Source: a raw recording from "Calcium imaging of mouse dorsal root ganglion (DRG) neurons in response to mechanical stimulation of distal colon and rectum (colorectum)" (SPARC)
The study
The authors image whole DRGs, T12 to S1, still connected to the mouse colorectum ex vivo, to find which sensory neurons respond to colorectal distension, mucosal shear and chemicals, and where they lie.

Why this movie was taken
It is one of many recordings surveying ganglia, not chosen for its content. T12 ganglion, male, 14.8 weeks, saline group. VGLUT2 sensory neurons express GCaMP6f (brighter when calcium rises); widefield. Stimulus, read from the file name: fluid flow along the colorectal lining; onset not recorded. Only a small share of a ganglion's neurons serve the colon. Top: fluorescence, reduced in size. Bottom: same field, aligned, each spot's rise over baseline relative to its surroundings (black none, white 4%), lightly smoothed in space and time; it hides field-wide changes, and focus shifts, movement or debris can light it up. Rings or crescents there during shifts are probably dust on the optics. 175 frames, 0 to 34.8 s, one in 12 of 2100 kept (about 0.2 s apart), so brief events can be missed. Scale not recorded; the record's pixel size and frame rate do not fit this file, so treat times with caution.

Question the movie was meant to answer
Do any neurons in this ganglion change their calcium signal during the recording, and if so which and when?

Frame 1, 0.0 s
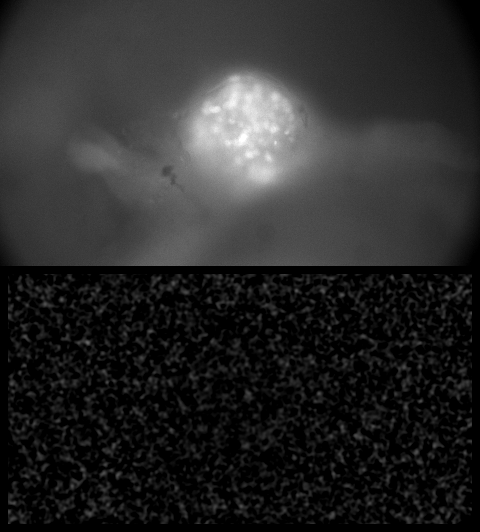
This T12 ganglion holds the cell bodies of sensory neurons whose axons split, one branch running to the periphery and the other to the spinal cord. The rounded swelling packed with bright somata is the ganglion, and the dim bands leaving it on either side are probably its nerve and root. A colonic afferent at this level would normally reach the gut through the splanchnic nerves. Flow shearing the lining should open mechanically gated channels in its endings, or act through signals from the epithelium. Spikes then travel to the ganglion and can invade the soma, where voltage-gated calcium channels open and GCaMP6f brightens. The test is whether any VGLUT2 neuron here does this; few should, since most T12 neurons serve skin, muscle and other viscera.

At the start the ganglion appears quiet: the rise map shows only fine speckle, no stronger over the ganglion than over the empty bath, so no soma stands above its baseline. The steady brightness differs greatly between somata, but that probably reflects GCaMP expression, resting calcium and depth in the tissue, and does not mark the bright cells as active. Out-of-focus light from deeper neurons also fills the ganglion and could dilute a small response.

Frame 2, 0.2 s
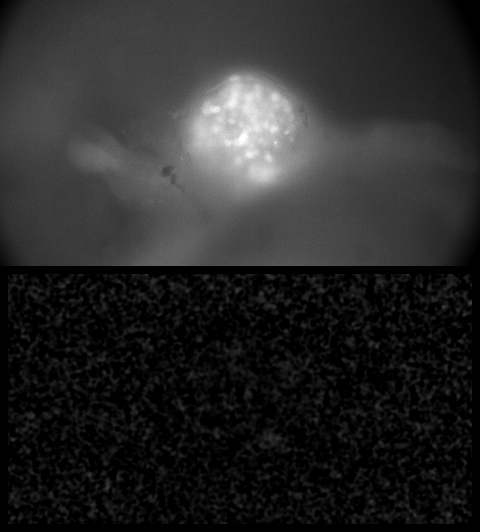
The ganglion stays essentially quiet, and no single soma brightens clearly. The one candidate is a faint, diffuse patch in the rise map over the blurred bright cluster at the ganglion's lower margin, where somata probably lie below the focal plane. It is about half a percent and hardly stronger than the speckle elsewhere, so I would not call it a response yet.

If neurons there were firing, each spike would add calcium faster than pumps and buffers clear it. GCaMP6f would then climb over the next few frames and, in other mouse DRG somata, return to baseline within 1 to 2 s [PMC6513768]. A small focus or tissue shift could produce the same smudge, because this cluster is bright and has a steep edge. Persistence, and confinement to a soma-sized spot, would favour calcium. With flow onset unknown, even a real rise here could not yet be tied to the colon.

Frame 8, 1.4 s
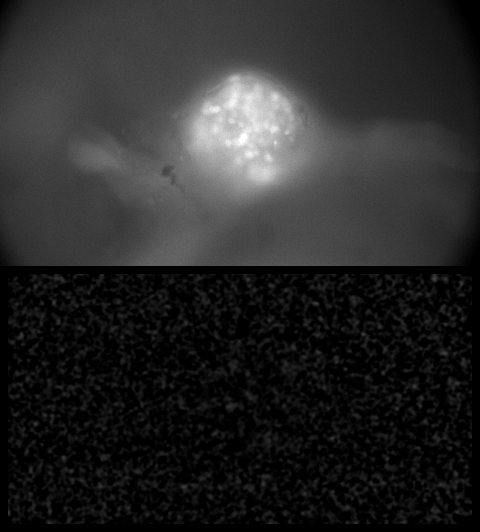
The ganglion's neurons remain quiet over this second or so, with no soma showing the quick climb and slower fade that a burst of spikes would produce. The faint patch over the blurred cluster at the lower margin persists to about 1.2 s without growing, then sinks almost into the speckle by 1.4 s. A second, equally weak haze lies over the somata toward the ganglion's upper flank, on the nerve side away from the debris.

The lower patch's persistence makes pure pixel noise less likely, but it does not establish firing. It could be the tail of calcium that entered a deep neuron before recording began and is now being pumped out. Slight focus drift, or early bleaching that differs between bright cells and their surroundings, would fit at least as well, since both patches are diffuse and show no onset. For now I would count no responders, although very few spikes in a deep soma could go undetected.

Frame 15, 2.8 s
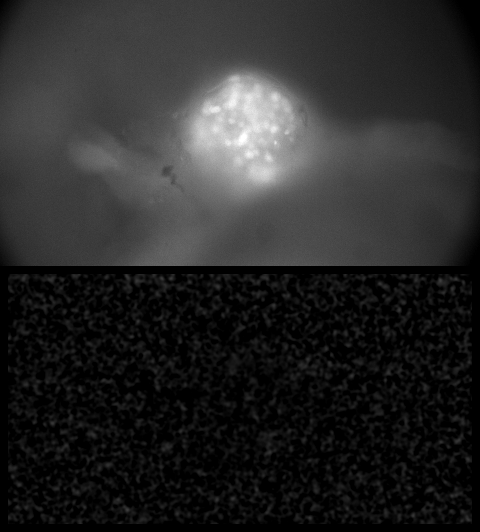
The ganglion's neurons stay quiet through 2.8 s: no soma rises above the speckle, and the bright and dim cells keep their relative brightness. Any spikes reaching these cell bodies are too few, or too deep, to lift GCaMP6f visibly here.

The haze over the blurred cluster at the lower margin has not gone. It hovers just above the speckle through most of this interval, with no clear climb or decay. That weakens my earlier idea of a calcium tail from firing before the recording, because pumps and mitochondria would normally have cleared much of such a load over nearly 3 s. A slight, steady focus offset or uneven bleaching now seems likelier, although a slow, sustained calcium elevation in a deep neuron cannot be excluded. The silence says little about colonic sensitivity, since flow may not have started.

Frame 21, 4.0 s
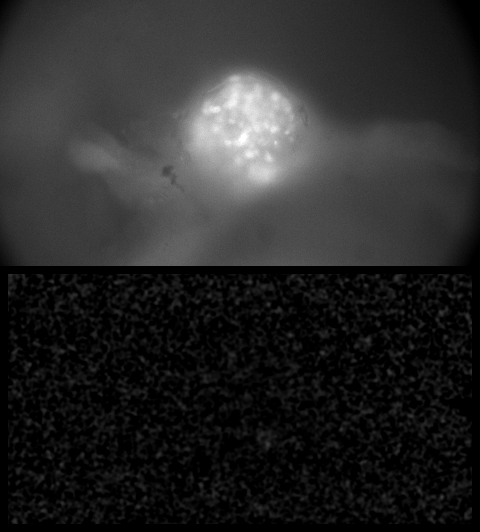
The ganglion's neurons show no definite calcium response up to 4.0 s: none of the sharply focused somata brightens, so no burst of firing is visible in the cells best placed to reveal one.

The blurred cluster at the lower margin keeps its faint rise in the same place. It looks slightly more compact at 3.0 s and again at 3.8 to 4.0 s, but the difference is no larger than the flicker between frames and stays well under 1% or so. Staying fixed to this cluster makes random noise an unlikely cause. A neuron below the focal plane, firing at a low, irregular rate, could hold calcium slightly raised, with scattered light spreading its signal beyond one soma. A small focus offset acting on this bright, steep-edged cluster explains the patch equally well. A step up followed by a decay over about a second would favour firing; so far there is neither.

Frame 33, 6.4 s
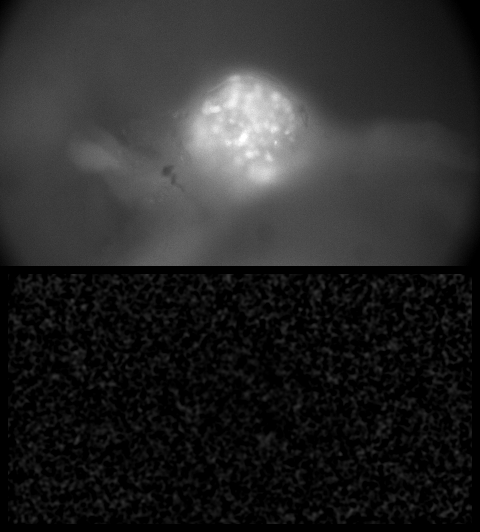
The ganglion's neurons stay quiet from 4.0 to 6.4 s. No soma shows a rise followed by a decay, and the sharply focused cells keep their relative brightness. Silence is the expected resting state: in other work, uninjured sensory somata receive almost no synaptic input and rarely fire on their own, so calcium stays low unless spikes arrive from the periphery. Either no flow-sensitive ending has been driven yet, or its soma is not among the cells visible here.

The blurred cluster at the lower margin still carries its faint haze, weaker around 4.8 s and slightly clearer at 4.4 and 5.6 s, but these swings match the frame-to-frame flicker. After more than 6 s with no growth or transient, a small focus offset or uneven bleaching remains the likelier cause, though a weak, sustained calcium elevation in a deep neuron is still possible. I count no responders so far.

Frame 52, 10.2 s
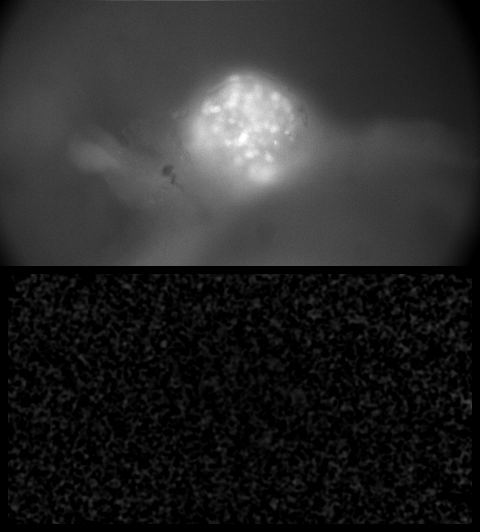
The ganglion's neurons remain quiet from 6.4 to 10.2 s, and no sharply focused soma shows a rise that builds over successive frames. The haze over the blurred cluster at the lower margin comes and goes near the speckle and is no stronger at 10.2 s than at 6.4 s, so calcium is not building up there.

At 10.2 s a similarly weak, diffuse smudge lies over the ganglion's flank on the side away from the debris, near a group of small somata. Flow-driven spikes reaching one neuron should brighten a soma-sized spot. This patch is broader and, at 0.3 to 0.4%, hardly above the noise. The somata stay as sharp as before, so a focus change has no support either, and chance flicker is the simplest reading. A deep neuron just beginning to fire could look the same at first. If so, the patch should grow and sharpen in the next frames. I still count no responders.

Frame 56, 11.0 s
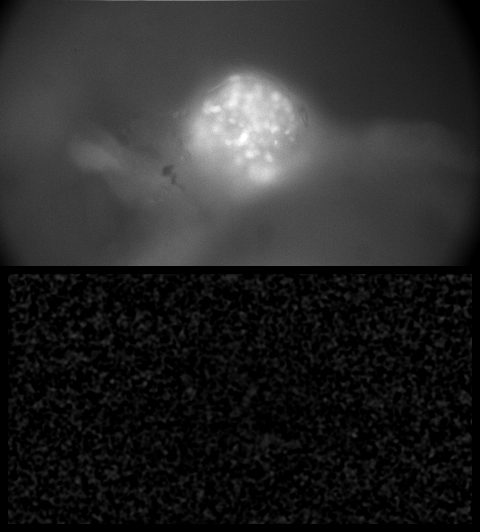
The ganglion's neurons stay quiet from 10.2 to 11.0 s. The smudge over the flank away from the debris neither grows nor sharpens into a soma. It is still barely visible at 10.4 s and lost in the speckle by 10.6 s, so it fails the test I set for a neuron starting to fire. The ganglion and surrounding tissue shift together over about half a second here, by only a few hundredths of a soma's width, which could disturb so weak a mark; the somata do not change in sharpness.

The blurred cluster at the lower margin keeps its haze, with no sustained climb. Two equally weak marks appear at 11.0 s, over the ganglion's debris-side edge and near its brightest central soma. Neither exceeds the usual flicker. Faint patches that come and go at different sites fit noise and small movements of a bright, uneven tissue better than spikes loading calcium into particular cells. I still count no responders.

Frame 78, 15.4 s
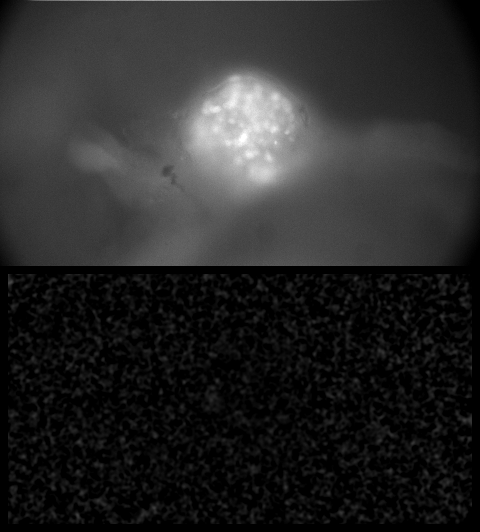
The well-focused neurons stay quiet from 11.0 to 15.4 s, but a weak rise builds on the ganglion's debris-side flank, over dim, blurred somata. It begins at about 13.8 s, climbs some 0.7% above its earlier level by 15.0 s and is still there at 15.4 s. It is compact, little broader than one soma, and starts before the ganglion and surrounding tissue shift slightly together at about 15 s, while the somata stay equally sharp. Spikes loading calcium into one deep neuron, diluted by light from its neighbours, could do this. But at this size noise and slow drift can do it too, so I would watch whether it grows.

The haze over the blurred lower cluster fades smoothly through this interval, continuing a slow decline relative to the rest of the ganglion. The decline has run since the start without any climb, which fits slightly faster bleaching or slow drift there better than calcium being pumped out after a burst. I still count no responders.

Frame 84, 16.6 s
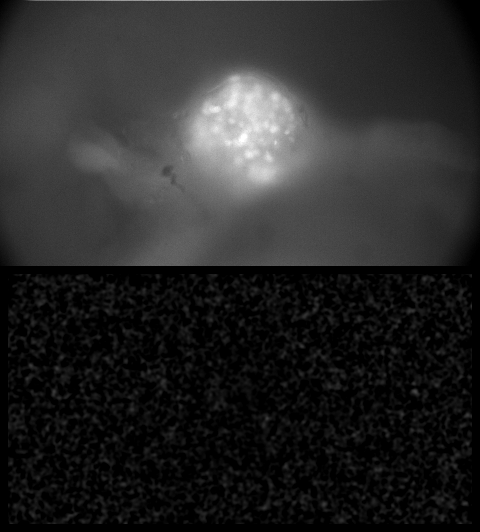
No neuron gives a convincing response from 15.4 to 16.6 s. The debris-side flank patch holds its 0.7% rise until about 15.8 s, then sinks toward its earlier level by 16.6 s. Its slow climb does not exclude calcium: in another flow recording of this same ganglion, neurons take up to about 2 s to climb and stay raised for seconds, but by 1.5 to 3%. This rise is several times smaller, so a deep neuron firing weakly and a chance drift over dim tissue both remain possible.

At 16.0 s a second mark steps up within one kept frame, by about 0.7%, beside a focused soma just above the blurred lower cluster, and decays over about a second. That shape and its cell-sized spread would suit a spike or two. However, single spikes in DRG somata usually give more than 3% [PMC6513768], dips of similar strength occur at this and other sites, and an equally bright fleck lies over the nerve region, where no somata are visible. I still count no responders.

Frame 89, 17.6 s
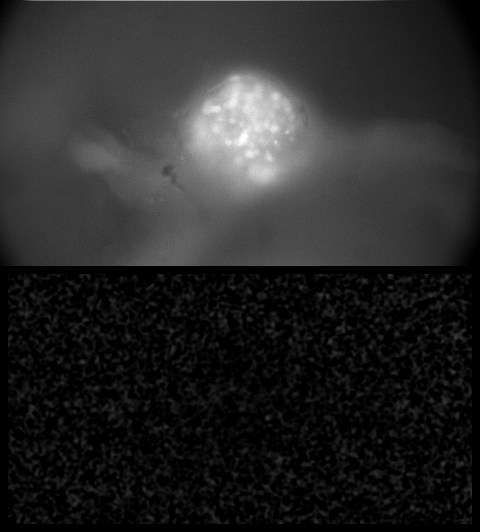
The ganglion's neurons stay quiet from 16.6 to 17.6 s, and both weak candidates fade out. The small mark near the somata above the blurred lower cluster no longer stands out from the speckle, and only an indistinct trace, if anything, remains on the debris-side flank. Both had risen before fading, as calcium entering and being cleared would, but they were so small that noise can do the same. The similar fleck over the nerve region also vanishes, as noise would. The ganglion and surrounding tissue also shift slightly together at about 17 s, by a few hundredths of a soma's width.

The speckle is weaker over the ganglion than over the dim surroundings, probably because bright tissue has proportionally less photon noise. A rise of about 2% across an in-focus soma should therefore stand out, which makes the silence of the superficial neurons fairly convincing. Deep cells remain poorly tested, because light from their neighbours dilutes their signal. Halfway through the recording I count no responders, and whether flow has begun is still unknown.

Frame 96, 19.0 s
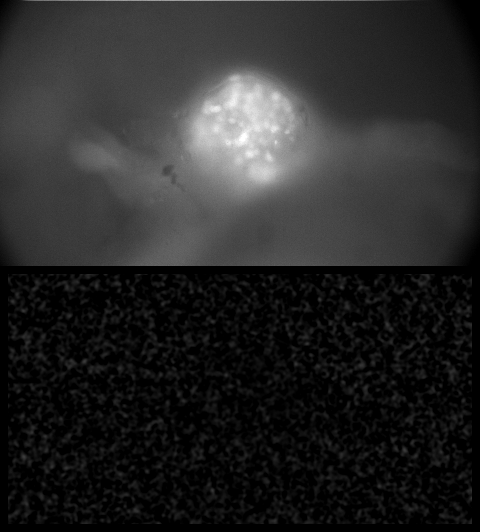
The ganglion's neurons stay quiet from 17.6 to 19.0 s. No soma rises over successive frames, and the sites that carried earlier smudges (the blurred lower cluster, the debris-side flank and the somata just above the cluster) stay within the speckle, which remains weakest over the ganglion itself. None of those candidates has resumed, so this interval gives no sign of a neuron firing in repeated bursts.

The silence does limit what flow could be doing if it is already on. A colonic afferent firing steadily under sustained shear should hold its soma's calcium raised across many frames, and none of the well-focused cells does. An ending that fires only a spike or two as flow starts could still be missed, because so small a calcium load might be lost in the noise or fall between the kept frames. I still count no responders.

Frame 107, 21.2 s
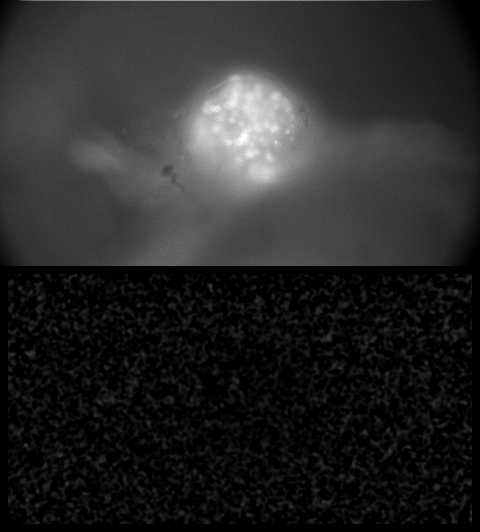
The ganglion's neurons stay quiet from 19.0 to 21.2 s. No in-focus soma builds a rise over successive frames, and the earlier candidate sites, including the blurred lower cluster, stay within the speckle. By 21.2 s a few faint flecks lie over the central somata, but an equally strong one appears over the empty bath beyond the ganglion's upper flank, where no cell bodies are visible, so they need no calcium explanation.

The quiet has now lasted several seconds since the last weak smudge faded. A burst lifting calcium in a superficial cell would probably have left a decaying tail across several kept frames, so a sizeable one is unlikely to have been missed. This fits a ganglion with few or no colonic afferents among its visible cells, but equally flow that has not started, or endings whose threshold the shear has not reached. I still count no responders.

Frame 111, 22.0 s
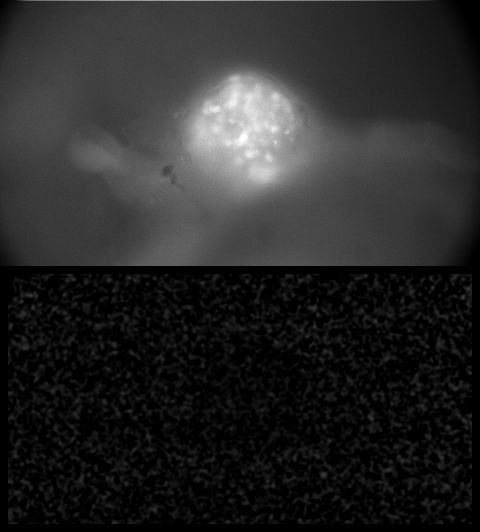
The ganglion's neurons stay quiet from 21.2 to 22.0 s, with no soma building a rise over successive frames. The faint flecks over the central somata at 21.2 s are lost in the speckle by 21.6 s without first growing, so they were noise rather than the start of firing. The most distinct fleck at 22.0 s lies beyond the ganglion's lower margin, where no cell bodies are visible, and the blurred lower cluster shows no renewed haze.

The well-focused somata therefore probably remain near resting calcium, with pumps and exchangers balancing the small leak into the cell and no detectable load from spikes. This short interval adds little about the colon: flow may not have begun, and an afferent firing only a few spikes, or lying deep, could still go unseen. I still count no responders.

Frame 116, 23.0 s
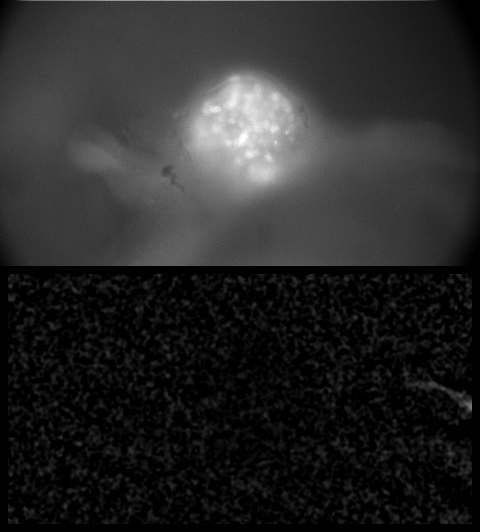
The ganglion's neurons stay quiet from 22.0 to 23.0 s. At 23.0 s the rise map shows a streak along the upper border of the nerve or root on the side away from the debris, strongest toward the field edge and absent at 22.8 s. In the fluorescence itself the band has neither brightened nor moved by 23.0 s. Because the map is smoothed across neighbouring frames, the streak probably announces a change just after this moment.

Spikes in the axons could in principle raise GCaMP6f there, but a conducted volley should brighten fascicles along their length toward the ganglion. This streak hugs one border and fades toward the ganglion, as expected if the band's far end shifts and brings brighter tissue over formerly dimmer bath. A tug from the attached tissue, colonic contraction or the start of flow could cause that, and the frames cannot say which. If flow has begun, a colonic afferent's soma might brighten soon. I still count no responders.

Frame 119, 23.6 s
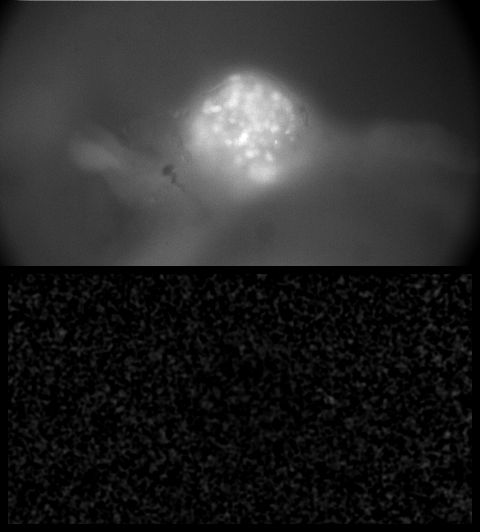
The nerve or root on the side away from the debris jerks at 23.2 s and is back at 23.4 s, while the ganglion's neurons stay quiet. Its upper border moves outward over the bath by about half a soma's width in that one kept frame. Bright and dark bands lie side by side along it, as when a structure is displaced; axonal calcium should brighten the fascicles themselves and could not clear so fast. A much smaller rebound follows at 23.6 to 23.8 s, as in an elastic tissue after a tug. A colonic twitch, a flow pulse or handling of the preparation could have pulled it; none is visible.

From 23.4 s the ganglion and surrounding tissue also sit slightly displaced, by less than a tenth of a soma's width, so the jerk was probably transmitted to the whole preparation. A faint fleck where the band meets the ganglion lingers to 23.6 s, barely above speckle and outside the clear somata. No soma brightens after the tug, so I still count no responders.

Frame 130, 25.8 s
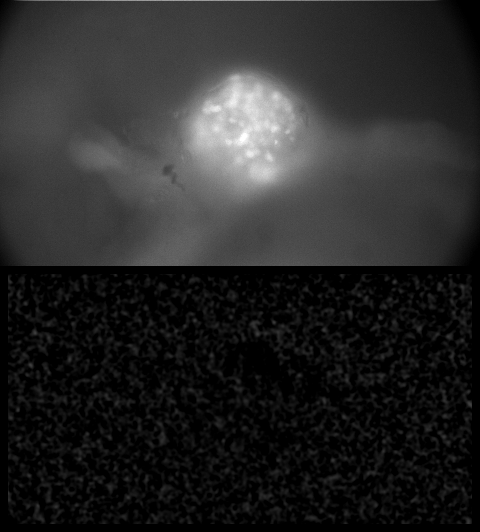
The ganglion's neurons stay quiet from 23.6 to 25.8 s. No soma brightens in the two seconds or so after the nerve or root moved, and the fleck where that band meets the ganglion is lost in the speckle by 24.0 s. If the tug came from flow or a colonic twitch, it drove no afferent among the well-focused cells hard enough to load its soma visibly with calcium.

At 25.8 s the speckle disappears over the upper somata and those on the side away from the debris, so this group has dipped slightly relative to its surroundings, while a faint rise borders the ganglion's upper edge. Resting neurons have little calcium to lose, and many would hardly lower it together within a few tenths of a second. Probably the ganglion is tilting, shifting or leaving focus slightly, spreading its light outward. A second tug is possible, so rises along its edges next should be distrusted. I still count no responders.

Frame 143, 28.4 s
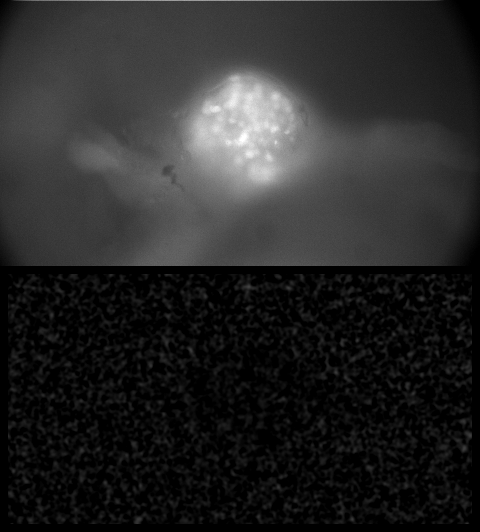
The ganglion's neurons stay quiet from 25.8 to 28.4 s, and the shared dip over the somata passes without any cell firing visibly. The dip deepens to its lowest point at 26.0 s, when the ganglion as a whole is about 0.7% dimmer and its somata are about 2% less sharp, and it reaches further down the flank away from the debris, with the faint rise still along the ganglion's upper edge. Brightness is back by 26.6 s. Neighbouring somata dimming, blurring and recovering together within about a second fits the ganglion tilting or leaving focus briefly and settling back. Calcium falling and refilling in many resting neurons at once would be hard to explain.

The second tug I raised as possible does not appear along the nerve or root. No soma brightens in the two seconds after recovery, so if flow or a colonic movement shifted the tissue, it did not visibly load any well-focused cell with calcium. I still count no responders.

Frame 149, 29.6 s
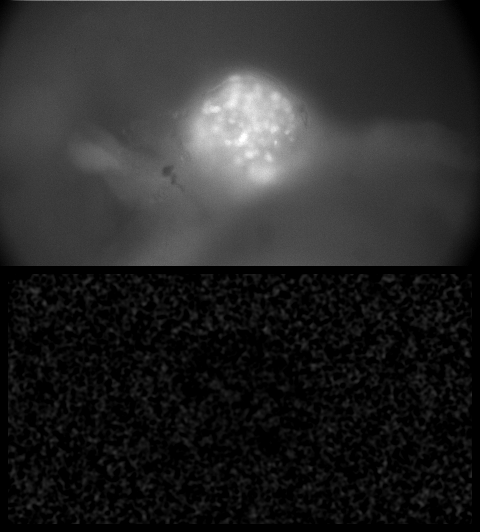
The ganglion's neurons stay quiet from 28.4 to 29.6 s. No soma builds a rise over successive frames, the bright and dim cells keep their relative brightness, and the rise map holds only flickering speckle, still weakest over the ganglion. The ganglion and surrounding tissue shift back together from 28.4 to 28.8 s, by less than a tenth of a soma's width, undoing most of the displacement left by the earlier tug. The border streak along the nerve or root does not return, nor does the shared dip over the somata.

This adds one modest point. About three seconds after the focus recovered, no well-focused cell shows a late response, which argues against a slowly recruited afferent, for example one driven by mediators released from a sheared epithelium, although such signalling can take longer than this and flow may not have started. Deep neurons, or cells firing only a spike or two, remain poorly tested. I still count no responders.

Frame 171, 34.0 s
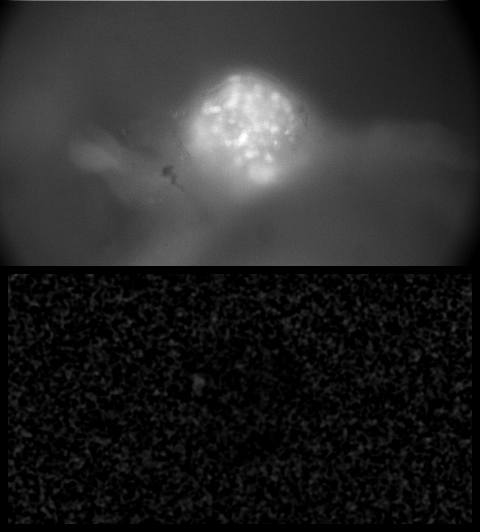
Two possible weak calcium rises appear on the ganglion's debris-side flank, while the well-focused somata stay quiet. One, lower on the flank, is clearest at about 32.0 to 32.6 s and then weakens. The other, further up the flank beside some focused somata, starts to lift at about 31.4 s, jumps to about 1% at 33.0 s and then holds near 0.7%; at 34.0 s it is compact, little broader than one soma, and the clearest mark over the ganglion. Both lie at least two soma widths from the 15.4 s candidate, so they do not show one neuron firing again.

A rise over 1 to 2 s that then holds is how some neurons respond in another flow recording of this ganglion, but those reach 1.5 to 3%. Here the change is hardly larger than noise and slow drift produce elsewhere. The ganglion also dims and blurs for about half a second at 33.2 s, probably a brief focus change, but the upper rise begins before it and outlasts it. A deep neuron firing sparsely is possible. I count tentative candidates but no confirmed responder; flow timing remains unknown.

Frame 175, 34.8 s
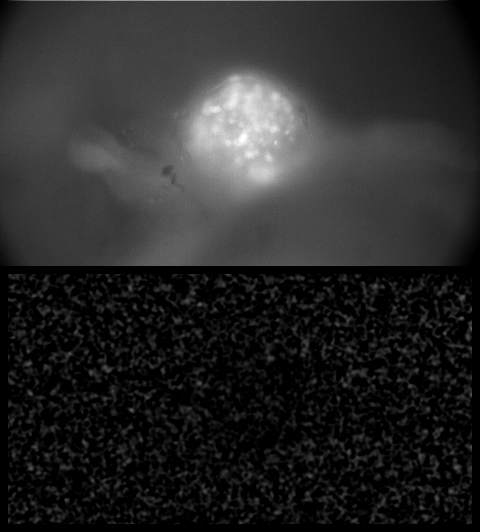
The upper flank candidate neither grows nor clearly decays before the recording ends, and no other soma in the ganglion brightens clearly. Measured against the rest of the ganglion it stays between about 0.3 and 0.8% from 34.0 to 34.8 s, so its apparent fading in the rise map is mostly flicker, and the last frame is noisier everywhere, perhaps from less smoothing at the end of the recording. Calcium held slightly raised in a deep, slowly firing neuron would look like this, but so would slow drift, and without a decay I cannot tell them apart. The blurred lower cluster lies about half a percent below its average, where its slow decline has brought it, so it gives no sign of a fresh tilt.

Overall, I count no confirmed responders and one doubtful candidate still present at the end. The well-focused neurons showed no convincing calcium transient, as expected if few or none serve the colon. Flow insensitivity cannot be concluded, because flow timing is unknown and deep or sparsely firing cells could be missed.

